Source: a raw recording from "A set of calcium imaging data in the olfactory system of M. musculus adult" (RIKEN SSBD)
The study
Two-photon GCaMP imaging in living adult mice of sensory neurons, their axon terminals in the olfactory bulb, and mitral/tufted cells, comparing activity during nasal airflow and during odors at several dilutions.

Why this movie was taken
It is one trial of a concentration series that also includes other octylamine dilutions, 'Pna' (probably phenethylamine) and blanks. The mouse is tracheotomized, with artificial sniffing at one cycle per 0.6 s (inferred). GCaMP3 (brighter when calcium rises) is in mitral/tufted cells, probably dendrites in glomeruli (inferred). Odor: octylamine 1:8100, read from the file label. Stimulus times are not recorded; onset near 55 s is inferred from other sampled trials, and the end is unknown. Both panels show the same 509 x 24 µm strip, 0.66 µm per pixel. Top: fluorescence, fixed contrast. Bottom: dF/F against the mean of 48-53 s, blurred 4 µm: black no change, red +30%, yellow +80%, white +150% or more, blue -25%, cyan -50%. 207 frames, 0.106 s apart, each the mean of 3 scans (about 6 frames per sniff), cover 48.0-69.8 s of a 73 s recording. Motion, bleaching and detector offset are not corrected. No breathing trace.

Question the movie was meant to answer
Does fluorescence in this strip change with the sniff cycle or during the odor period at this dilution, and if so where and when?

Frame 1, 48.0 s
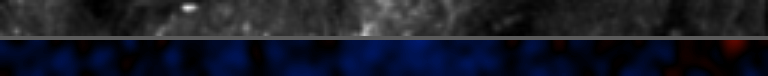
Mitral and tufted cells carry the olfactory bulb's output. Each typically sends an apical dendritic tuft into one glomerulus, where axons of sensory neurons sharing one odorant receptor release glutamate onto it, while local interneurons restrain both sides. The resulting depolarization and spiking let calcium into the dendrites, and GCaMP3 reports that calcium with a lag of a few tenths of a second. In other work, airflow alone can drive this pathway, since many sensory neurons respond to mechanical pressure, so artificial sniffing may pace the bulb even without odor. This trial asks whether dilute octylamine adds to, or reshapes, that rhythm.

The strip is long enough to cross several glomeruli; its brighter, finely textured patches, separated by dim gaps, are probably dendritic neuropil, and one compact bright body about 10 µm across may be a tufted cell body or thick dendrite. The inferred odor onset is still about 7 s away, so the cells should be at rest apart from airflow. Calcium signal sits slightly below the baseline mean over much of the neuropil, most continuously in the central bright patch, with one small spot above it near one end. This could be the trough between sniff-driven responses, but noise, tissue motion or slow drift could look the same in one frame.

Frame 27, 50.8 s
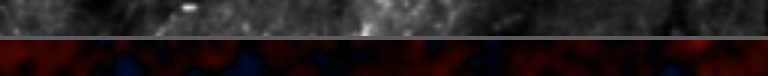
Before odor, the mitral/tufted dendrites carry a weak, shared calcium rhythm that is probably set by airflow. The central neuropil rises and falls once every 0.60 s, matching the inferred sniff: it is low at 48.0, 48.5, 49.2, 49.8 and 50.4 s and high between these times. The swing is about 10% either side of the baseline mean in the centre and only 3-5% in most other patches. Regular reversals rule out slow drift as the cause of the first dip. In anesthetized mice breathing without odor, mitral and tufted cells also lock their calcium to the sniff (PMC7378796).

The neuropil does not all move together. The near-end patch peaks about 0.1 s after the centre in each cycle, so one can be raised while the other is already low. Glomeruli may follow airflow at different phases because receptor input and local inhibition differ, and because mitral and tufted cells prefer different sniff phases. Tissue movement is a weak explanation, since the dendrites stay in place and the compact body hardly changes brightness with the sniff. No glomerulus shows a strong, sustained response.

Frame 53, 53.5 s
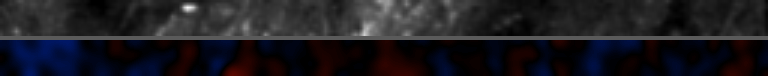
The mitral/tufted dendrites still follow the 0.60 s airflow rhythm, as expected before the inferred odor onset, and no glomerulus keeps a raised calcium level. The central neuropil peaks near 5-8% above baseline in each cycle and falls about 10% below it between, the deepest trough being about 13% at 52.1 s. Within a few tenths of a second it is above baseline again, so this is an ordinary sniff trough and need not mean inhibition.

The near-end patch keeps its own timing, reaching its lows near 51.6, 52.2, 52.8 and 53.5 s, about 0.1 s after the centre each time. A lag that repeats in every cycle is hard to ascribe to noise, and it exists without odor, so it is probably a property of how each glomerulus receives or shapes airflow-driven input. A brief shift in focus would be expected to dim the compact body as well, but that body does not show a comparable dip with the sniff.

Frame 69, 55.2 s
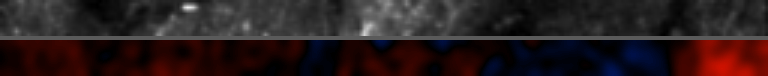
One glomerulus at the far end may be starting to respond to octylamine. Its mitral/tufted dendrites swing only 3-4% around baseline until 55.1 s, then jump by about 15-20% on average, and about 30% in places, within a single 0.1 s frame. The rise fills the neuropil beyond the dark gap, about 50 µm of it in view, and is the strongest patch-wide increase there so far. So abrupt a rise fits synchronous receptor input driving one glomerulus's dendrites, and its timing matches the inferred odor onset. One strong sniff response could look the same, so it must persist or recur.

A few dendrites beside the compact body are also about 10% up, but the central and near-end neuropil are only recovering from a normal trough. The glomerulus across the gap is slightly below baseline, no lower than in its ordinary sniff troughs, so this need not be lateral inhibition. Such a local rise makes a shared focus shift unlikely. Until now the strip has kept its 0.6 s rhythm, with troughs near 53.4, 53.9 and 54.6 s.

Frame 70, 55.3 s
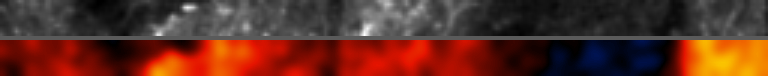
The odor response now spreads across several glomeruli, the far-end one leading by about one frame. Within 0.1 s its mitral/tufted dendrites climb to about 60% above baseline. The broad neuropil patch between the compact bright body and the central patch jumps from near baseline to about 40%, with bright dendrites beside the body near 60%. The central patch reaches only about 25% and the near-end patch about 15%. The rises at the far end and beside the compact body greatly exceed the pre-odor rhythm, which supports octylamine-driven input. The central rise is less certain, because that patch also climbs by about 10% at this moment in a trial of the same series without odor.

The staggered start may reflect differences in receptor sensitivity, with the best-tuned sensory axons reaching firing threshold earlier in the sniff. The glomerulus across the gap from the leader stays slightly below baseline. Its receptors may not detect this dose, or interneurons may be restraining it. The compact body barely changes while the adjacent neuropil brightens, so the recruitment is selective and not a shift of the tissue.

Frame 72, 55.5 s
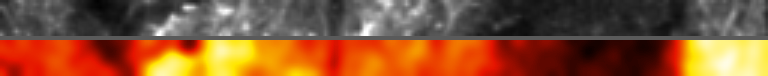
The mitral/tufted dendrites are now strongly recruited along most of the strip, with the steepest rise already slowing. The far-end glomerulus climbs from about 60% to roughly 120% above baseline. The neuropil beside the compact body reaches about 95-120%, gaining most of this by 55.4 s and little afterwards. This slowing probably means that the first sniff's burst of receptor input is passing its peak, while GCaMP3 lags the underlying calcium. The central patch reaches only about 45-50% and the near-end patch about 35%, so the response is graded.

Receptor sensitivity may set this grading, but so may inhibition between glomeruli. Part of the central rise is probably not octylamine, because the same patch gains nearly 20% around this moment in a no-odor trial, perhaps from switched airflow or traces of odor.

The dim glomerulus recovers from slightly below baseline to slightly above, a change no larger than its pre-odor swings, so it gives no sign of sustained inhibition. The compact body rises by less than 10% while fine processes around it brighten; it may belong to a cell serving another glomerulus, or be an unhealthy GCaMP-filled cell.

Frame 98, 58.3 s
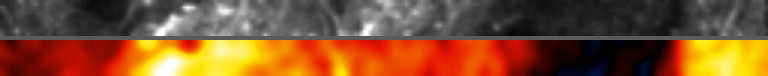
The octylamine response is now sustained, pulses with every sniff and adapts at different rates in different glomeruli. Dendritic calcium is highest at about 56.0 s, when the far-end glomerulus and the neuropil beside the compact body reach about 135-140%, with places at or above 150%. Both then peak every 0.6 s, and each peak is lower than the last. The drop at 56.9 s is one trough in this rhythm; the signal rebounds by 57.2 s. Five sniffs of response rule out one strong sniff.

The near-end patch fades most, from about 50% to 15%. Central peaks fall from about 70% to 40%, with troughs down to 20%, the far-end peak is near 85-90%, and neuropil beside the compact body still holds about 100-150%. Receptor adaptation, reduced transmitter release and growing interneuron inhibition could all contribute.

A thin process in the gap beside the central patch rises slowly to about 80% by 57.2 s and stands out as its neighbours fade, perhaps a later-recruited dendrite. The compact body gains about 20-30%, possibly light from its neighbours. The dim glomerulus joins only briefly, reaching about 17% near 56.1 s, and is back at baseline by 58.3 s.

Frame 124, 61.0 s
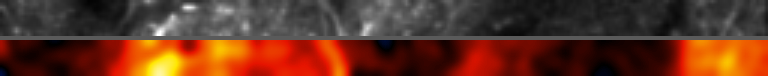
The octylamine response is a pulsing signal riding on a declining plateau, probably because each sniff renews receptor input while adaptation and inhibition weaken it. In mice with another GCaMP in mitral/tufted cells, the loss of response after long odor exposure was traced mainly to the sensory neurons (PMC4585128). In the central patch, calcium peaks every 0.6 s, at about 30-40%, and falls between peaks to about 17% near 58.7 s, 10% near 59.3 s and 7% at 61.0 s. The peaks hold better than the troughs, so it is mostly the sustained part of its response that is fading. The low at 61.0 s is one of these troughs, not odor offset.

The far-end glomerulus also pulses, from peaks of about 90% falling to 77% and troughs of 40-55%, and runs about 0.1 s behind the centre. Its lag before odor was only about 0.03 s, so strong odor drive seems to delay or prolong its response to each sniff. Neuropil beside the compact body weakens gradually, with its strongest spot still well above 100%. The thin process holds about 50% while the adjacent central patch empties, so it probably belongs to a differently driven cell. The near-end patch swings only between about 5% and 15%, and the dim glomerulus stays near baseline.

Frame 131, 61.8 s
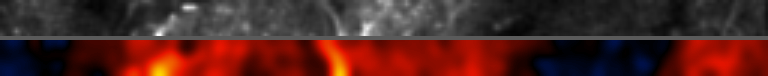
The strongest responders are now losing their drive together, probably because the odor has just ended. After a last peak at 61.2-61.3 s, the far-end glomerulus falls from about 60% to 20% and the neuropil beside the compact body from about 65% to 25%. Both drop well below their previous sniff troughs of about 40% and 50% without turning upward again. The strongest spot beside the body drops from about 130% to 70%. Two separate patches failing in the same sniff suggests lost input more than adaptation, which had been gradual. In octylamine trials at two higher doses the far-end glomerulus also collapses at this time.

The central patch keeps its rhythm. Its mitral/tufted dendrites reach about 33% at 61.2 s, are nearly empty by 61.6-61.7 s, and are refilling at 61.8 s. This pulse need not be odor, because airflow alone drove the same rhythm before the stimulus.

The thin process stays near 45-50%, barely pulsing, perhaps from slower calcium clearance. The near-end patch rises briefly, then dips slightly below baseline, as does the dim glomerulus.

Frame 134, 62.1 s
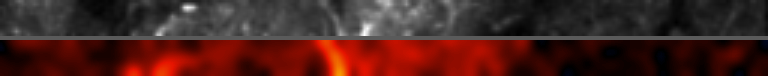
The odor-driven response keeps collapsing in the strongest responders while the central glomerulus completes another calcium pulse. The far-end glomerulus drops from about 20% to 5% above baseline, and the neuropil beside the compact body from about 25% to 15%, its strongest spot going from about 70% to 40%. Neither turns up with this sniff. Because both decline together, the end of odor input explains them better than a sniff missed by one adapted glomerulus. The remaining slow fall probably includes the time GCaMP3 and the dendrites need to clear calcium.

The central mitral/tufted dendrites reach about 34% above baseline at 61.9 s, then slip to about 20%. The previous peak was 0.6-0.7 s earlier, one inferred sniff, and no higher. Receptor input is therefore still renewed there, by airflow, by lingering odor or by both.

The near-end patch and the dim glomerulus recover from slight dips meanwhile, each at its own phase. The thin process peaks near 60% with the centre, then eases to about 45-50%, so it does pulse modestly, although some of this may be light from the centre.

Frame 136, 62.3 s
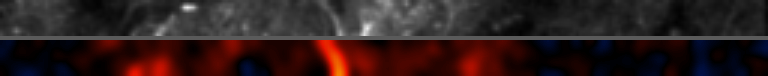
The mitral/tufted dendrites are in another trough between sniff responses, and the strong responders have reached the end of their odor response. In the central glomerulus, calcium signal falls from about 20% above baseline to 9% within 0.1 s, then barely changes at about 7%. Its earlier troughs were near 61.0 and 61.7 s, so the rhythm stays at one pulse per inferred sniff. The steep drop is unlikely to be tissue movement, because the fine structures stay in place and the compact body does not pulse comparably with the sniff.

The far-end glomerulus slips to or slightly below baseline. Its odor-driven excitation has probably ended with the stimulus, and the small negative values are within pre-odor swings and need not mean inhibition.

The thin process still holds about 40-45%, and small spots beside the compact body about 25-35%. These dendrites may clear calcium slowly or still receive input, so a few elements outlast the broad neuropil response.

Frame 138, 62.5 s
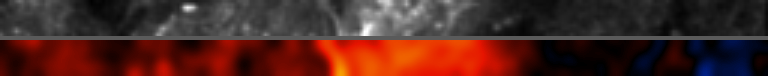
The central glomerulus fires its next calcium pulse on schedule, and this one is larger than the last. Its mitral/tufted dendrites climb from about 7% above baseline to 27% within 0.1 s, then to about 40%, 0.6 s after the previous rise. The pulse exceeds the peaks of 31-34% in the last sniffs of the odor period and far exceeds the pre-odor swings of about 10%. Because the strong responders have just gone quiet, the centre may be released from inhibition that they recruited, or traces of octylamine may still reach a sensitive receptor. Changed responsiveness to airflow is also possible.

The far-end glomerulus stays slightly below baseline and does not rise with this sniff, as expected if its odor input has ended. This selectivity argues against tissue movement as the source of the central pulses.

The pulse stops sharply at the thin process, which gains little at about 45-50%. Beyond it, neuropil beside the compact body stays near 10-15%, its spots fading, while the near-end patch begins to recover to about 10%, later than the centre.

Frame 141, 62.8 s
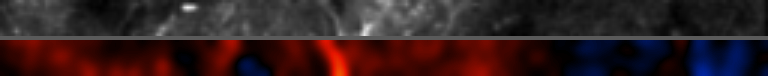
The central glomerulus empties again after its sniff pulse. Its mitral/tufted dendrites fall from about 40% above baseline to 30%, then 20%, and reach roughly 9% by 62.8 s, near the level of the trough at 62.3 s. Each burst of receptor input therefore probably ends well before the next inferred sniff, and most of the calcium is cleared within 0.3 s.

The near-end patch peaks about 0.1 s later, at 62.6-62.7 s and only about 18%. The same lag was present before odor, so it probably belongs to the glomerulus's airflow-driven timing and need not reflect weak odor drive. The thin process drops from about 47% to 33%, below its earlier troughs, so its long-lasting calcium is now waning too.

The far-end glomerulus stays about 5-8% below baseline without an obvious pulse. Post-excitatory inhibition could lower it, but so could bleaching or slow drift after a strong response, and the deficit is small.

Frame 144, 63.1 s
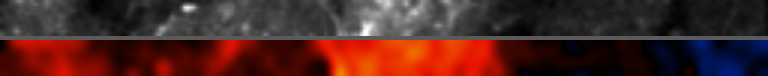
The central glomerulus fires another sniff-timed pulse, its mitral/tufted dendrites rising from about 13% above baseline to 34% between 62.9 and 63.0 s, then to nearly 40%. The last comparable rise was about 0.6 s earlier, one inferred sniff. Its whole neuropil rises together, probably because sensory axons sharing one receptor drive all its dendrites at once. The recent pulses are not shrinking, so this glomerulus is not visibly adapting. With the strong responders silent, its input may be airflow acting on a more excitable glomerulus, or lingering odor.

The near-end patch is close to baseline at 62.9 s and reaches about 18% only at 63.1 s, again roughly 0.1 s behind the centre, the same lag as before odor. The thin process recovers to about 40%, so its earlier drop was at least partly a trough.

The far-end glomerulus stays about 8% below baseline through this sniff, while its dim neighbour returns toward baseline. Lost odor drive plus drift or mild inhibition could explain this.

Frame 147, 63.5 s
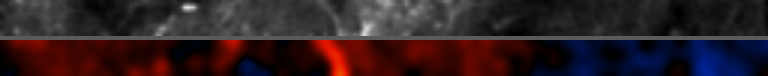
The central glomerulus again empties between sniffs. Its mitral/tufted dendrites fall from nearly 40% above baseline through roughly 30% and 20% to about 8% at 63.5 s. The previous comparable low was at 62.8 s, so the trough also recurs at about one inferred sniff, probably because receptor input stops before the next inhalation.

The near-end patch instead gains slightly at 63.2 s, to about 20%, and fades clearly only by 63.5 s. Its roughly 0.1 s lag thus appears in this pulse's fall as well as its rise. The thin process is near 33%, the same as in its last trough, so it still holds more calcium than its neighbours, perhaps through slower clearance or continuing input.

The dim glomerulus slips to about 4% below baseline, probably its own sniff trough. The far-end glomerulus stays low, lowest at about 9-10% below baseline in a narrow band beside the gap. Uniform bleaching would not confine the loss this way, but local inhibition or a small tissue shift could.

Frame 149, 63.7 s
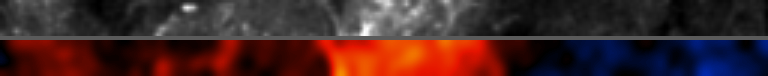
The central glomerulus fires yet another sniff-timed pulse. Its mitral/tufted dendrites climb from roughly 8% above baseline to about 22% at 63.6 s, then to about 40% by 63.7 s. The previous rise began 0.6 s earlier, again one inferred sniff, and this pulse is already about as large. Receptor input to this glomerulus is therefore being renewed without clear fatigue. One small part of the neuropil near the thin process is still only about 10% up at 63.6 s and catches up 0.1 s later. This is probably noise in a single sniff, because averaged over repeated cycles that part keeps time with the rest.

The near-end patch dims slightly at 63.6 s and only begins to recover at 63.7 s, consistent with its lag. The thin process gains little, reaching about 40%, so the abrupt boundary between it and the neuropil nearly disappears. The far-end glomerulus and its dim neighbour remain slightly below baseline. The dim glomerulus normally peaks later in the cycle than the centre, so its silence at this moment does not show that it misses the sniff.

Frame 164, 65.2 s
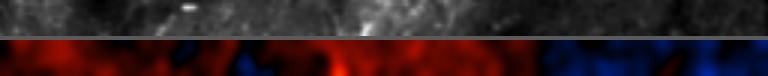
The sniff-paced rhythm persists in the central glomerulus even though the strong octylamine responders have returned to rest, so its pulses have outlasted the probable odor offset near 61.5 s. Its mitral/tufted dendrites peak at about 41-44% near 63.8, 64.3 and 64.9 s and fall to 12-17% between, including at 65.2 s. The peaks are 0.6 s apart and equally large, so receptor input is not visibly fatiguing. In the one no-odor trial compared, the centre drops below its starting level after the stimulus period, which suggests that octylamine left something behind here: residual odor, or a lasting change in excitability.

The near-end patch peaks at about 22-25% in each cycle, roughly 0.1 s after the centre, and is low at 64.2 s while the centre is already rising. The dim glomerulus follows the same late timing, near or just above baseline at 63.9 and 64.5 s and about 5% lower between. Its swing is no larger than before odor and is probably airflow-driven.

The far-end glomerulus stays about 4-9% below baseline, and neuropil beside the compact body stays at about 5-15%; their odor drive has probably ended.

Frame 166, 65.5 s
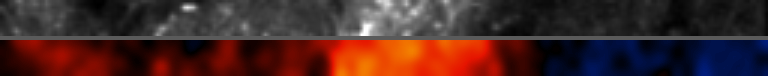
The central glomerulus fires its next sniff-timed pulse, equal in size to its recent predecessors. Its mitral/tufted dendrites climb from about 12% above baseline to 24% at 65.4 s, then to about 43% at 65.5 s, 0.6 s after the last high. Input is still renewed with each inferred sniff, and there is no fatigue. A response to lingering odor would be expected to shrink as the air clears, so equal pulses about 4 s after the strong responders collapsed make simple washout less likely, without excluding it.

The response ends abruptly at both edges of the glomerulus, with adjacent neuropil at only about 10%, and the fine bright structures brighten in place. That fits input from one receptor type better than tissue movement. The thin process rises too, to about 35%.

The near-end patch is lowest at 65.4 s and only starts recovering at 65.5 s, again lagging. The dim and far-end glomeruli stay about 5-8% below baseline, not yet rising.

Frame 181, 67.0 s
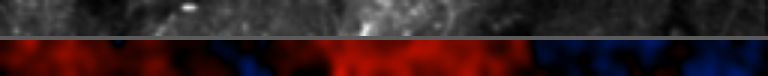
The central and near-end glomeruli keep pulsing with the inferred sniff, both at a steady strength. The central mitral/tufted dendrites peak at about 45% at 65.6 and 66.1 s and 49% at 66.7 s, about 0.6 s apart, and fall to 16-18% between and at 67.0 s. Their drive therefore shows no fatigue and may be growing slightly.

The near-end dendrites swing from about 7% in each trough to 22-24% in each peak, about as large as in the sniffs before. These pulses are nearly twice the size of its pre-odor rhythm. Having faded during the odor, this glomerulus may have recovered from adaptation or from inhibition recruited by its stronger neighbours. Its lag of about 0.1 s persists: it is still raised as the centre falls, and low as the centre refills.

Neuropil beside the compact body swings weakly just above baseline, and the far-end and dim glomeruli stay at or slightly below it. With those strong responders silent, the continuing pulses are more likely to be airflow responses enlarged after the odor, or responses to traces of it, than full odor drive.

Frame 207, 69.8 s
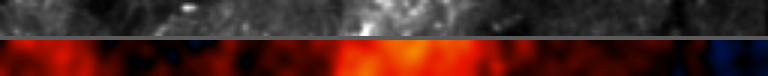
The central and near-end glomeruli keep pulsing to the end of the movie, so their mitral/tufted cells are probably still driven at every sniff. The central dendrites peak at about 42-48% every 0.6 s, with lows of 14-15%. The near-end dendrites peak about 0.1 s later and slowly weaken, from about 24% at 67.5 s to 16-17% near 69.2 and 69.8 s. This slow decline could mean fading traces of odor or a gradual return to normal excitability.

The dim glomerulus swings only about 3-5% around baseline at its own late phase, and the far end stays 1-9% below baseline, probably reflecting airflow. These separate timings argue against a shared focus shift. The thin process has faded to about 15-25%, a gradual decline that fits slow calcium clearance or slowly ending input.

Octylamine thus probably recruited several glomeruli from about 55.2 s until about 61.5 s. The most strongly driven ones then fell silent together, while the central and near-end glomeruli kept sniff-locked pulses larger than the pre-odor rhythm.

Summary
Mitral/tufted dendrites receive glutamate from sensory axons sharing one receptor, while interneurons restrain both; GCaMP3 reports the resulting calcium with a lag. From 48 to 55 s the dendrites already pulsed every 0.60 s, by about 10% either side of baseline in the central glomerulus and 3-5% elsewhere, probably paced by airflow. From 55.2 s several glomeruli were recruited within about 0.3 s. The far-end glomerulus led, reaching about 120% at 55.5 s and 140% at 56.0 s, followed by neuropil beside the compact body and, more weakly, the central and near-end glomeruli; one dim glomerulus rose only briefly, to about 17%. All then pulsed with the sniff on a declining plateau. After a last peak at 61.2-61.3 s the far end and the neuropil beside the compact body collapsed together, half gone by 61.7-61.9 s, which probably marks odor offset. The central and near-end glomeruli kept pulsing until 69.8 s, to about 40-50% and 16-25%, more strongly than before odor. Adaptation and inhibition probably shaped these differences, but neither was measured.

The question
Yes on both counts. Sniff-cycle modulation is present throughout, at 0.60 s in every glomerulus. It is unlikely to be tissue movement, because the dendrites stay in place to within about 0.1 µm and the compact body varies only about 2% at that rhythm; small focus changes are not excluded. The odor period, about 55.2 to 61.5 s, brings large rises at the far end and beside the compact body. A no-odor trial of the series shows only a brief flicker of about 10% at the far end, so its response is octylamine's. In that trial the centre still rises by 20-35% during the same period, so part of its response here is probably switched airflow or residual odor. Single octylamine trials at two higher doses show a similar far-end peak but smaller central responses (about 17% and 10% on average in the early odor period, against 57% here). One trial per dose cannot establish dose dependence, and the link to sniffing is inferred without a breathing trace.

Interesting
1. When the strong responders fall silent near 61.8 s, the central and near-end glomeruli pulse more strongly (62.5-69.8 s), nearly twice their pre-odor amplitude. In the no-odor trial and the phenethylamine trial the centre instead drops below baseline at this time. Release from inhibition, traces of octylamine or raised excitability could explain it. I am confident of the difference, unsure of the cause. Repeated trials with an odor sensor in the airstream, and with and without GABA receptor blockers, would separate these.

2. The near-end glomerulus follows the centre by about 0.1 s before odor, after odor and in the no-odor trial, so this lag is set by airflow and circuit, not by octylamine. During odor it shortens to about 0.05 s, while the far end's lag grows from about 0.03 to 0.09 s and the dim glomerulus's from about 0.06 to 0.19 s. Odor may thus shift each glomerulus's sniff phase. Confidence is high for the lag, moderate for the shifts, which are about one frame. Mitral and tufted cells lock to different sniff phases in other work (PMC7378796), so imaging each type with recorded airflow would test this.

3. A thin process beside the central glomerulus rises slowly, to about 80% at 57.2 s, and holds 30-50% while its neighbour empties (61.7, 62.3, 63.5 s), fading to about 20% by the end. It may belong to a differently driven cell or clear calcium slowly. Confidence in the contrast is fairly high, in its cause low. Sparse labelling to trace the cell, with electrical recording, would help.

